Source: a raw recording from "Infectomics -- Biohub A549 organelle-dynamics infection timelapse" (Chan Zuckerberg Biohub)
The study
Live A549 human lung adenocarcinoma cells carrying fluorescent reporters are imaged over time by combined label-free and light-sheet fluorescence microscopy, to follow organelles with and without flavivirus infection. With this marker, 30 fields (five wells) were filmed with Zika virus and 6 fields (one well) uninfected.

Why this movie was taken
It is one field of that collection, given Zika virus at MOI 5 and not chosen for what it shows. Left: fluorescence, green = TOMM20 (mitochondria), magenta = pAL17 (viral infection reporter). The record does not say how pAL17 works; from general knowledge, such sensors are anchored in the endoplasmic reticulum and move into the nucleus once the viral protease cuts them. Right: label-free phase of the same field, one plane. 61 frames, 30 min apart, 5 to 35 h after infection (taking the archive's 'hours post perturbation' as the first frame); 0.227 µm per pixel. Fluorescence is a projection that may not span the whole cell depth, shown at gamma 0.7 with fixed contrast; the brightest parts can saturate. Bleaching, drift and focus are uncorrected.

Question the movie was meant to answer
Do the reporter's location and brightness, the mitochondria and the cells' shape change over these 30 h, in which cells, and when?

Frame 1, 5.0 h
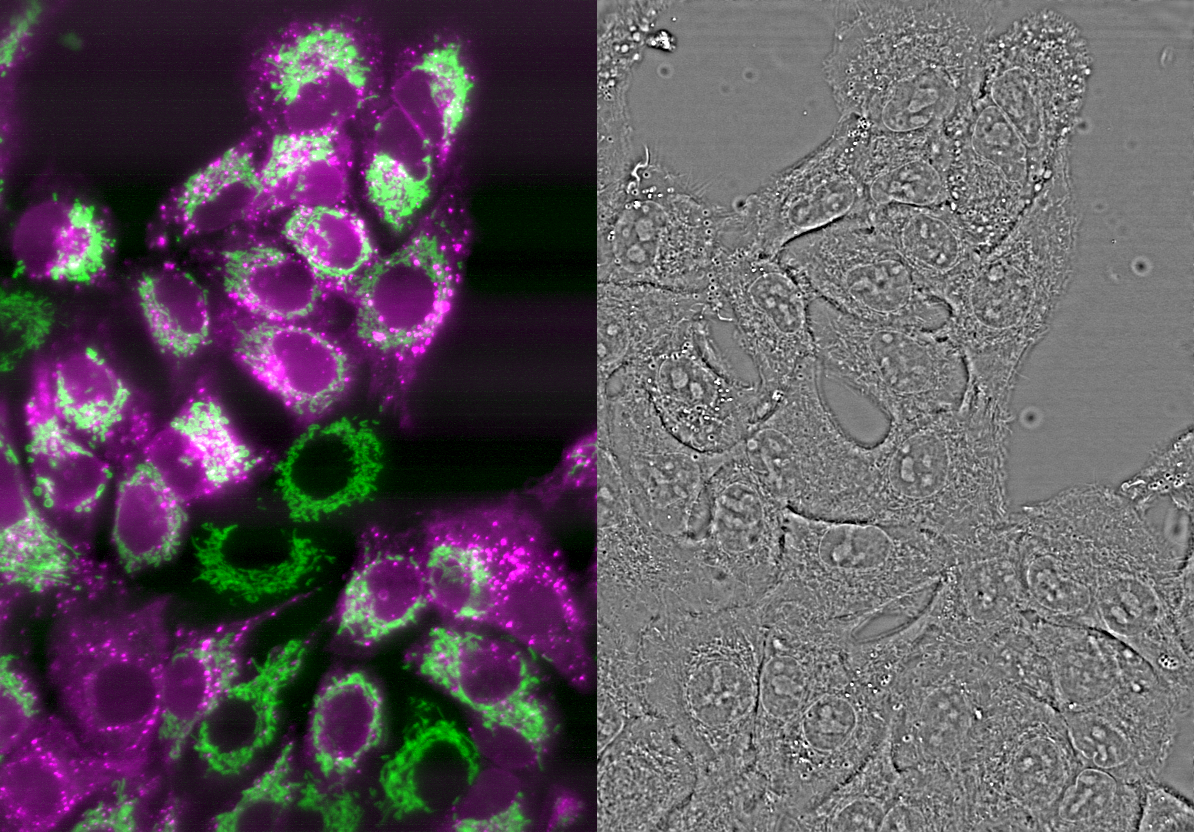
These A549 lung epithelial cells grow as a spread, adherent sheet with open gaps, and Zika virus has had about five hours to enter them. Flaviviruses are known to translate their genome at the endoplasmic reticulum (ER) into one polyprotein, which the viral protease NS2B-NS3 helps cut, and then to remodel ER membranes into replication sites. If pAL17 works like similar sensors, that protease would free it from the ER to enter the nucleus, while TOMM20, in the mitochondrial outer membrane, shows whether the mitochondrial network is rearranged.

For now the cells look healthy: they are flat and joined to neighbours, with smooth oval nuclei and distinct nucleoli in phase. Their mitochondria form short tubules and threads, ringing the nucleus in some cells and packed to one side in others. pAL17 already varies greatly: many cells have a moderate, diffuse signal over the nucleus plus bright perinuclear puncta, perhaps lysosomes or reporter aggregates. This early nuclear signal is therefore not proof of infection; it could be uncut reporter above or below the nucleus in the projection, background leak, or early cleavage. A few cells have TOMM20 but almost no pAL17, probably because they express little reporter, so they may stay silent even if infected. A later rise in nuclear over cytoplasmic pAL17, cell by cell, would be the informative change.

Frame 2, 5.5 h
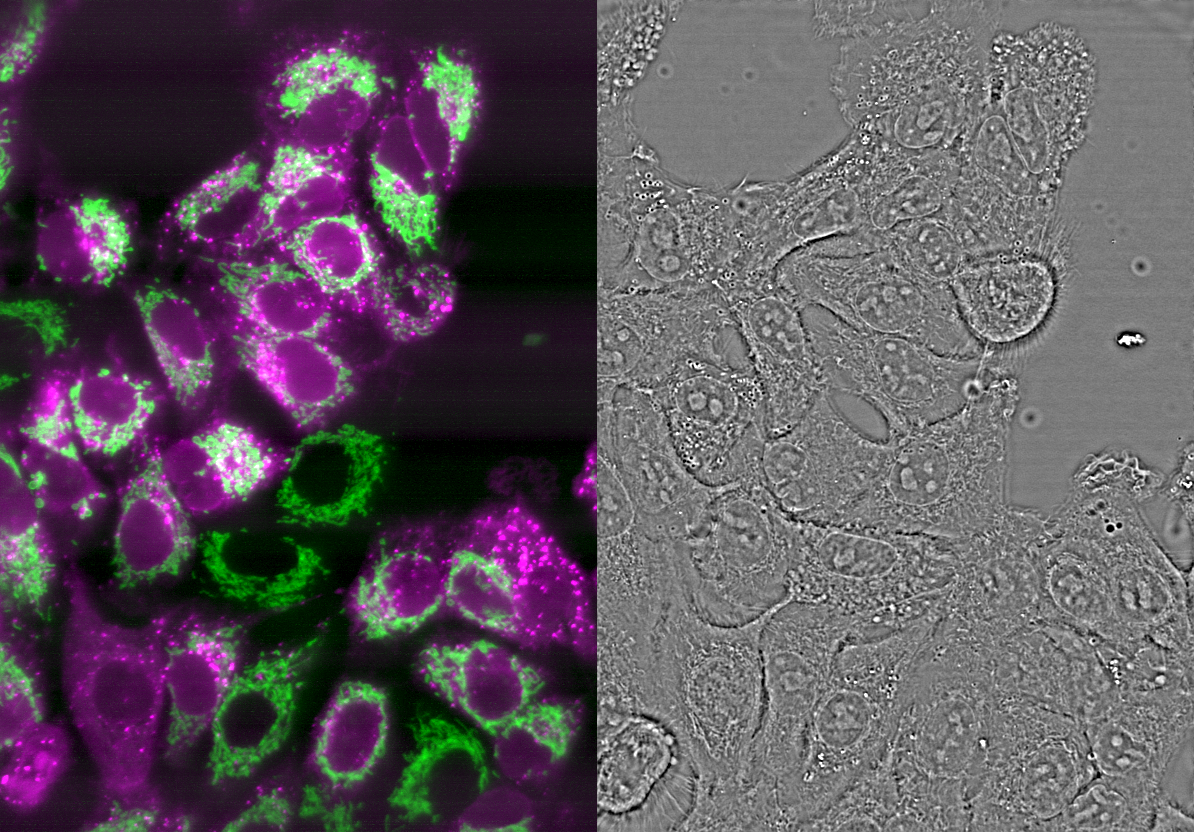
Two cells have rounded up within half an hour, most likely to enter mitosis rather than because the virus is killing them. One sits at the free edge of the upper cluster, the other at the lower-left edge. In phase, each has pulled in its flat margins but remains tethered by fine radial retraction fibres, with no blebbing. Early detachment or death is still possible; division into two daughters would settle it.

In the upper cell, TOMM20 now marks short, scattered mitochondria around a small dark centre, and the former diffuse nuclear pAL17 is gone. Nuclear envelope breakdown would explain this by mixing a nuclear pool into the cytoplasm, with condensed chromosomes perhaps excluding it, although a taller cell may also lie partly outside the projection. The lower-left cell's pAL17 looks brighter as its body compacts, so concentration could explain it without viral cleavage.

Most other cells keep their mitochondrial arrangement and pAL17 pattern, with no clear nuclear rise.

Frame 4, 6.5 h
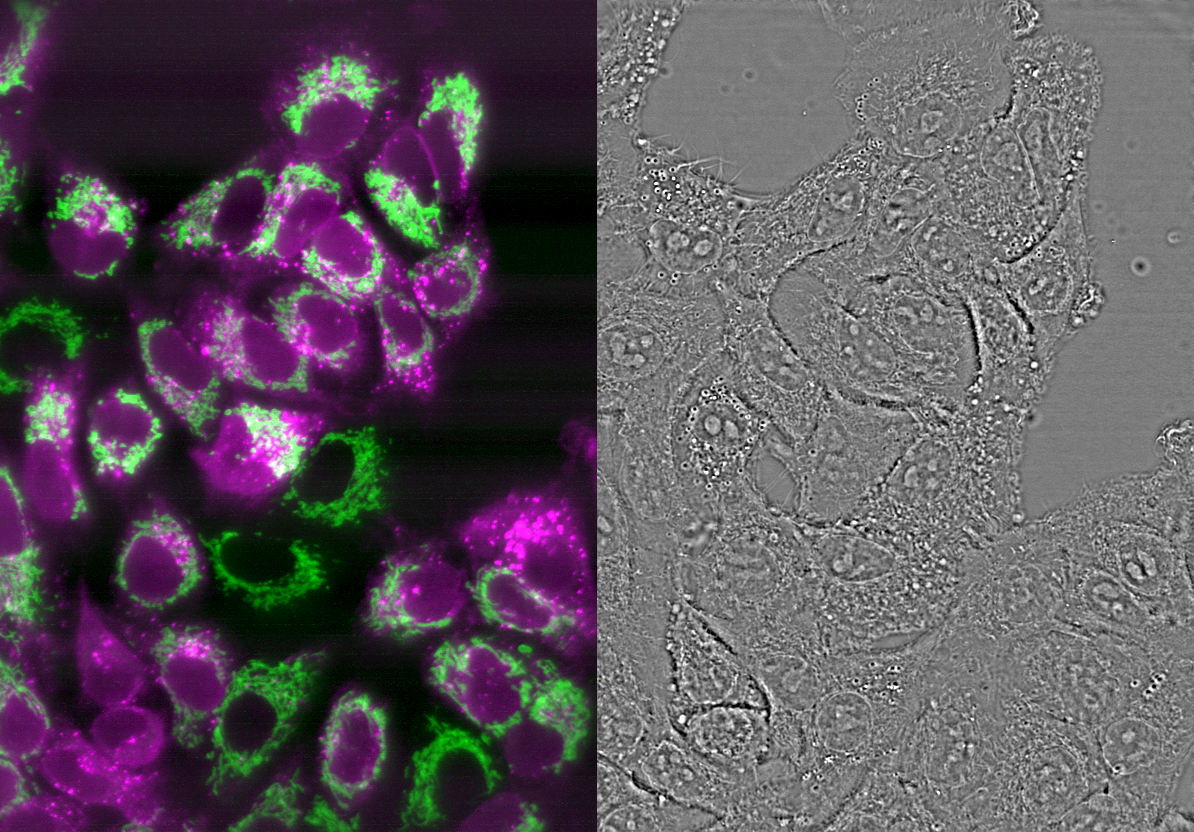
Mitosis is confirmed in the upper rounded cell: by 6.0 h it has split into two small daughters, and by 6.5 h both have flattened back onto the substrate, with nuclei visible in phase and TOMM20-labelled mitochondria gathered around them. Diffuse pAL17 is back over both nuclei, which supports a pool that disperses at nuclear envelope breakdown and is re-imported afterwards; this says little about viral cleavage.

The broad, diffusely pAL17-positive cell nearby at lower left follows the same course faster. Still spread at 5.5 h, it is round at 6.0 h and gives way to two bright, compact neighbours at 6.5 h, most likely its daughters. The earlier lower-left rounded cell has also respread, arguing against death, although its daughters are hard to assign.

So cells still divide despite virus exposure. In the mid-cluster cell with densely packed mitochondria, pAL17 becomes brighter and more diffuse, but without clear nuclear enrichment; compaction or thickening could explain this as well as an early reporter response.

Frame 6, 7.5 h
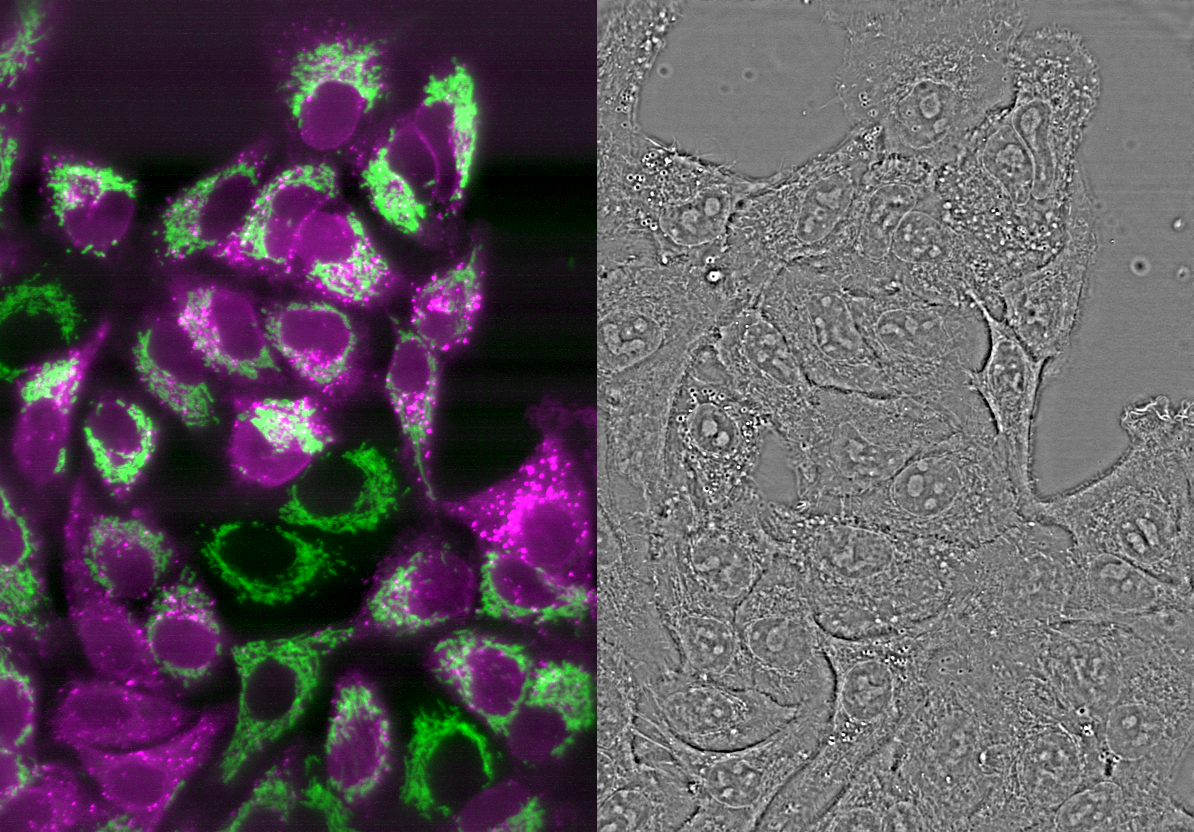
The cells are mainly respreading and migrating, with no convincing sign yet of viral cleavage of pAL17. The two lower-left daughters flatten quickly: compact at 6.5 h, they are broad by 7.0 h, and one trails a long process past its neighbours by 7.5 h. Their pAL17 dims as they spread, which fits thinning, and fills nucleus and cytoplasm without clear nuclear enrichment. TOMM20 is barely detectable in them, probably from low reporter expression rather than mitochondrial loss.

At the free edge, the lower of the two daughters born at 6.0 h narrows into a spindle with a long tail stretched toward the lower cluster, and TOMM20-labelled mitochondria and pAL17 puncta extend into it, while its sister stays above it. The puncta-rich cell across the gap ruffles its margin into the free space; ordinary A549 motility after division could explain both.

In the mid-cluster cell, the diffuse pAL17 brightening has partly reversed, weakening the case for an early reporter response. Its mitochondria remain densely packed beside the nucleus, while phase still shows a flat cell with intact nucleoli.

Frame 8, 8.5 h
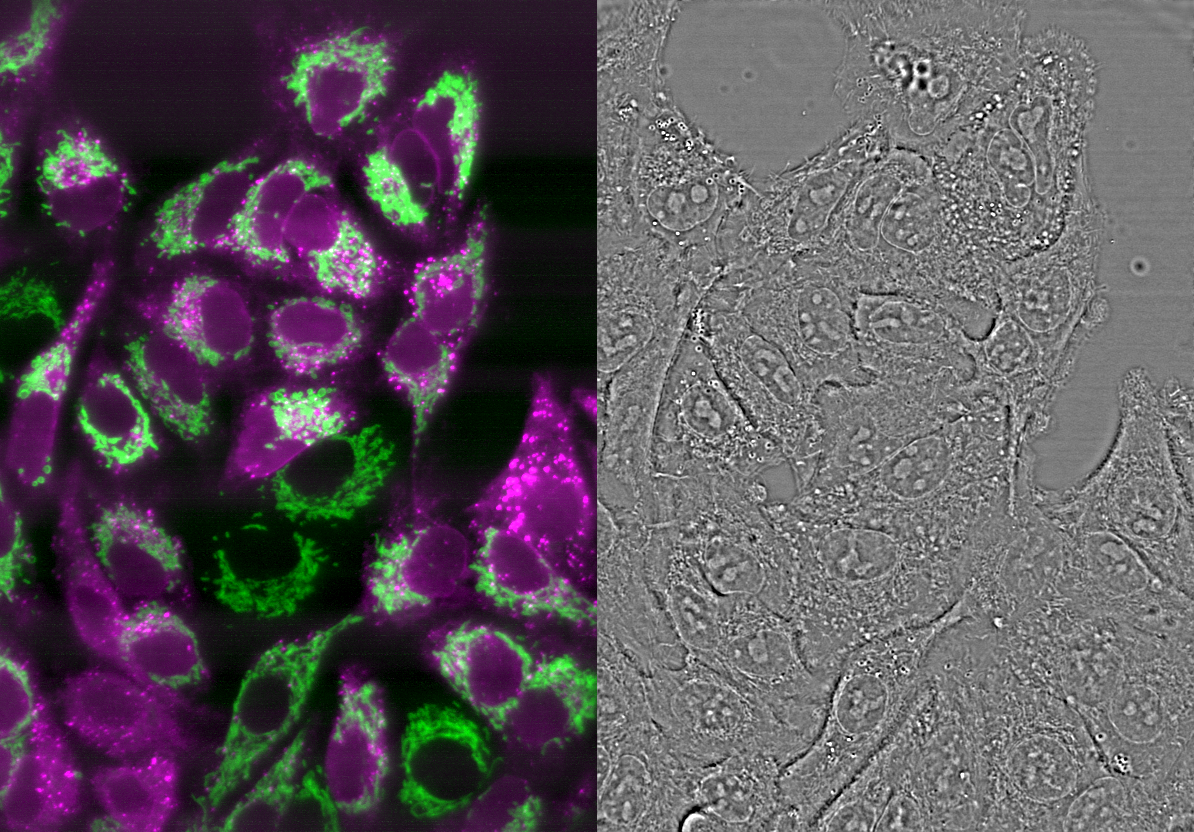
The sheet is still remodelling by ordinary motility, and no cell shows a convincing shift of pAL17 into its nucleus. The spindle daughter at the free edge shortens its long tail and draws its body up against its sister above, its nucleus and TOMM20-labelled mitochondria becoming more compact. The puncta-rich cell across the gap turns its ruffling margin into a tall, pointed protrusion, and in the cell pressed against its lower side the nucleus is still dimmer than the pAL17-bearing rim around it, as expected for uncut reporter on ER and nuclear envelope.

Mitochondria move with the cell bodies. In the top cell they spread from a cap to surround the nucleus, while in the lower of the two pAL17-poor cells they shift from a ring to a crescent.

In the mid-cluster cell and the neighbour to its left, TOMM20 now outlines small hollow rings, suggesting swollen or doughnut-shaped mitochondria. Both have strong TOMM20, so reporter expression or light stress could explain this as well as infection. The mid-cluster cell's diffuse pAL17 lies over its own nucleoli and runs into a tapering corner; the clear oval nuclear outline beside it belongs to the pAL17-poor neighbour. The signal is therefore probably largely nuclear, but it has not brightened since 7.5 h.

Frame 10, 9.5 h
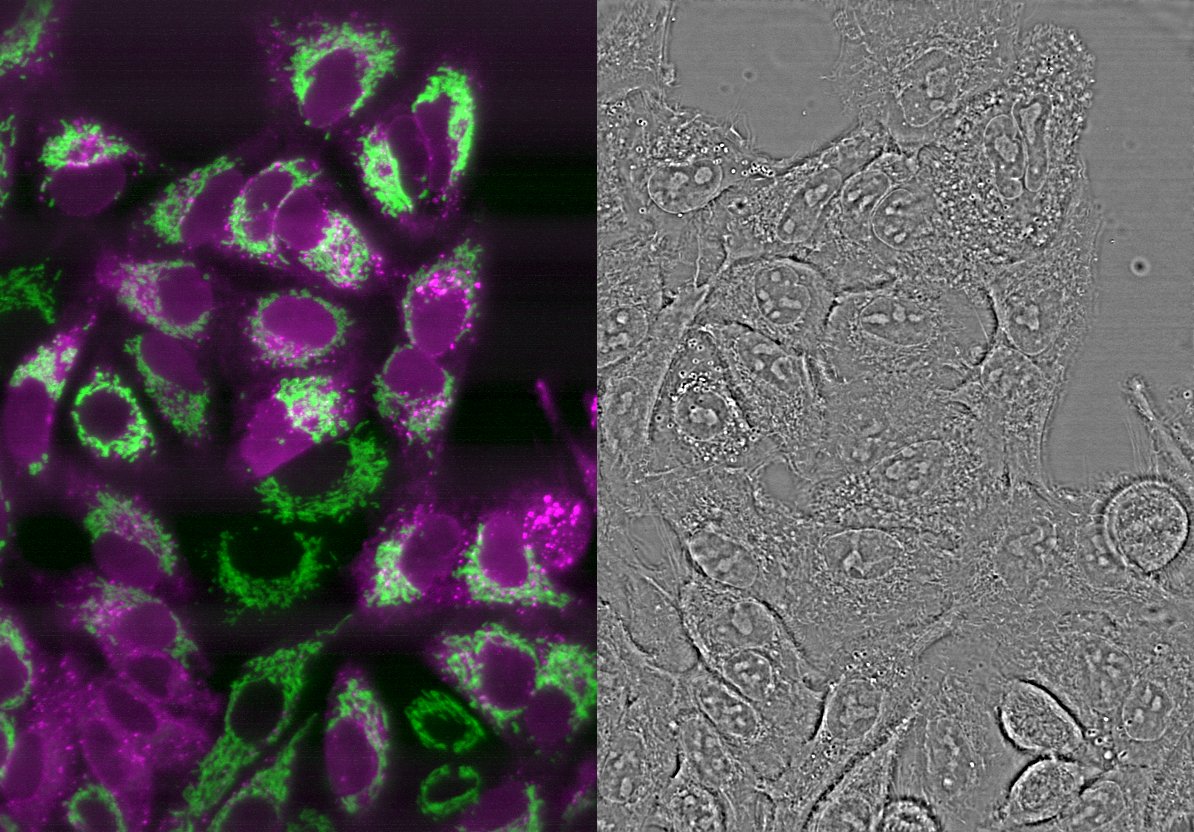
The sheet is still proliferating. The lower-right cell with strong TOMM20 and almost no pAL17 is flat at 8.5 h, contracts into an angular, thick-edged body by 9.0 h, and is two compact daughters by 9.5 h. Both inherit TOMM20-labelled mitochondria, which partly encircle dark centres, probably the chromatin or re-forming nuclei.

The puncta-rich cell at the gap is still spread at 9.0 h but a smooth sphere at 9.5 h, its former protrusion left as a thin stalk. Mitotic entry is likely, since no blebbing is visible, but only division would exclude virus-induced rounding. Its pAL17 puncta stay distinct while the diffuse signal dims, as in the first rounding cell; reporter dispersal or a taller cell partly outside the projection could explain this.

The cell just left of it shows the first possible reporter response: its nucleus, dimmer than the surrounding rim at 8.5 h, is now evenly filled and about 1.5 times brighter. Import of cleaved pAL17 is possible, but the neighbour's rounding also changes what overlaps it. The mid-cluster cell keeps its mitochondrial rings and an unchanged diffuse pAL17 signal. The spindle daughter has fully retracted its tail by 9.0 h.

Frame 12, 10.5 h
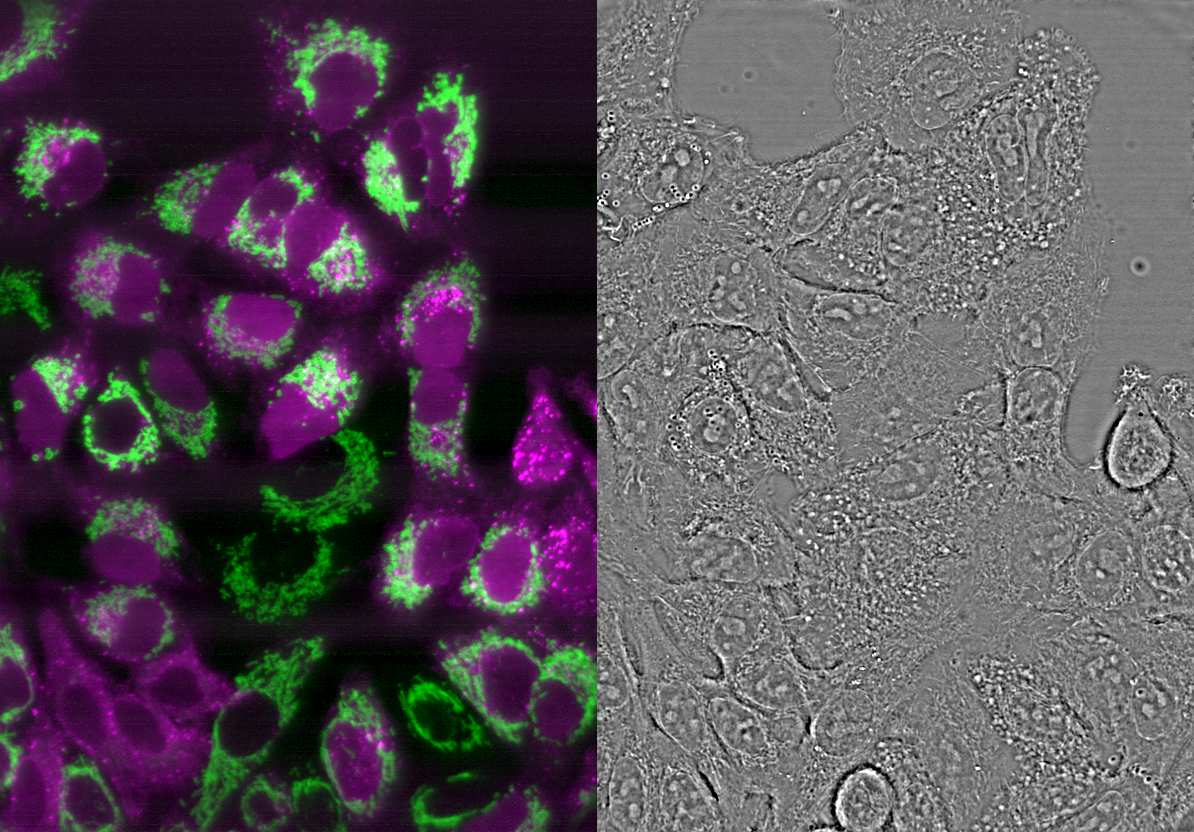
The puncta-rich cell at the gap has completed mitosis, so its rounding was not virus-induced death. By 10.0 h it is two round daughters, and by 10.5 h the lower one has flattened with a nucleus visible in phase, while the upper is a thick teardrop with a ruffling tip. Both inherit pAL17 puncta, which fits vesicles or aggregates that persist through division. The upper daughter's brighter signal is probably partly its compact shape, not viral cleavage.

The pAL17-poor daughters at lower right respread quickly, their TOMM20-labelled mitochondria drawing out around dark nuclei. From 10.0 h phase shows refractile granules crowding their cytoplasm and that of the lower mid-field pAL17-poor cell; vacuoles, lipid droplets or post-mitotic stress are possible. Another rounded cell at the bottom edge may be dividing, but its outcome is unclear.

In the cell left of the puncta-rich pair, mitochondria close from a horseshoe into a ring and the nucleus is now clearly brighter than its cytoplasm, about 1.8 times its level at 8.5 h. Compaction may add to this, but it cannot easily reverse a nucleus from dim to bright, so this is the best candidate for protease-released reporter. The mid-cluster cell keeps its mitochondrial rings and shows no rise.

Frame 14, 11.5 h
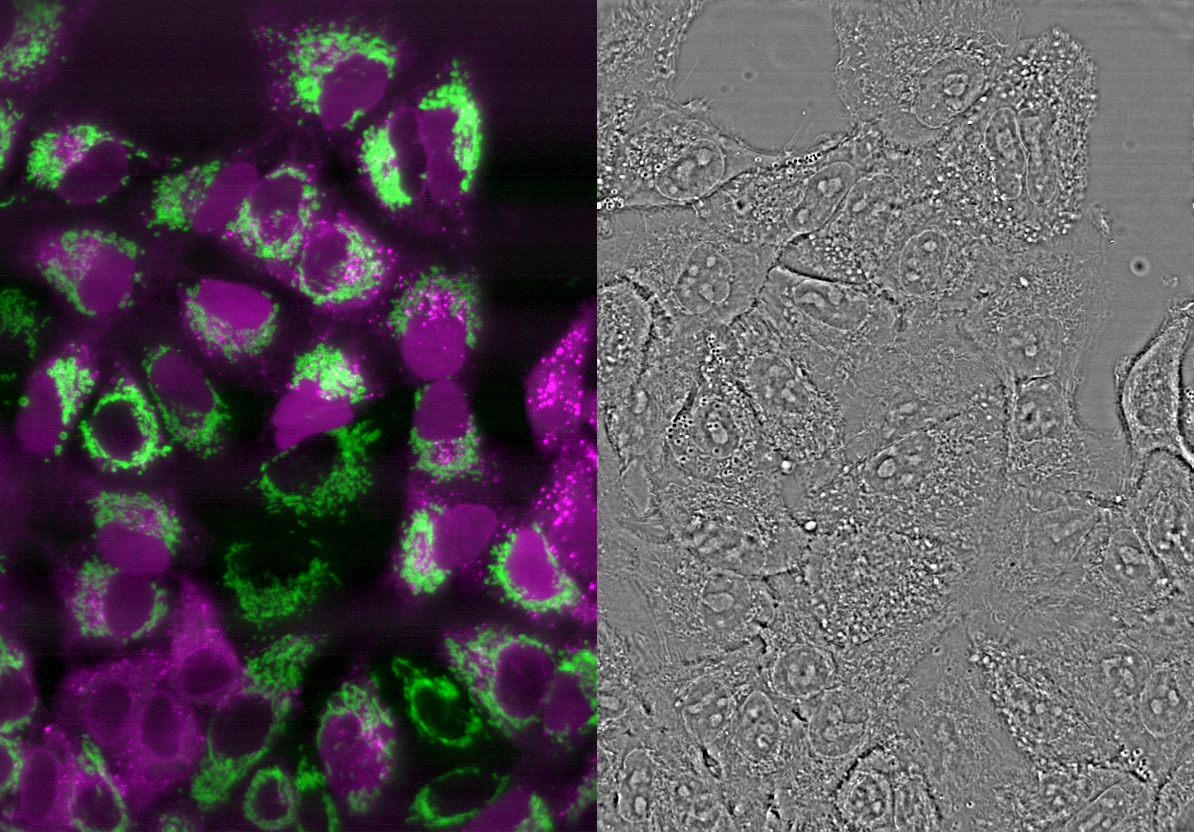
PAL17 is now accumulating in one nucleus while most cells finish division. In the candidate cell beside the puncta-rich daughters, nuclear pAL17 reaches about twice its 8.5 h level by 11.0 h and holds at 11.5 h, even though its mitochondrial ring reopens toward a horseshoe, so compaction alone does not explain it. A dengue reporter of this design entered nuclei from about 8 h (PMC9640912), so the timing suits viral cleavage. Its left neighbour's nucleus just begins to brighten. In the lower-left group, nuclei are clearly dimmer than the cytoplasm, which fits reporter still held outside them.

The upper puncta-rich daughter at the gap changes from a teardrop to a broad, elongated cell by 11.5 h. Its diffuse pAL17 dims while its puncta persist, supporting compaction as the cause of its earlier brightness. The rounded cell at the bottom edge also flattens, with a nucleus visible by 11.0 h and a close neighbour that may be its sister.

Mitochondria spread around the nucleus in a central upper-cluster cell. Hollow TOMM20 rings persist in the mid-cluster cell and seem to appear in another cell on the left, but do not by themselves show infection.

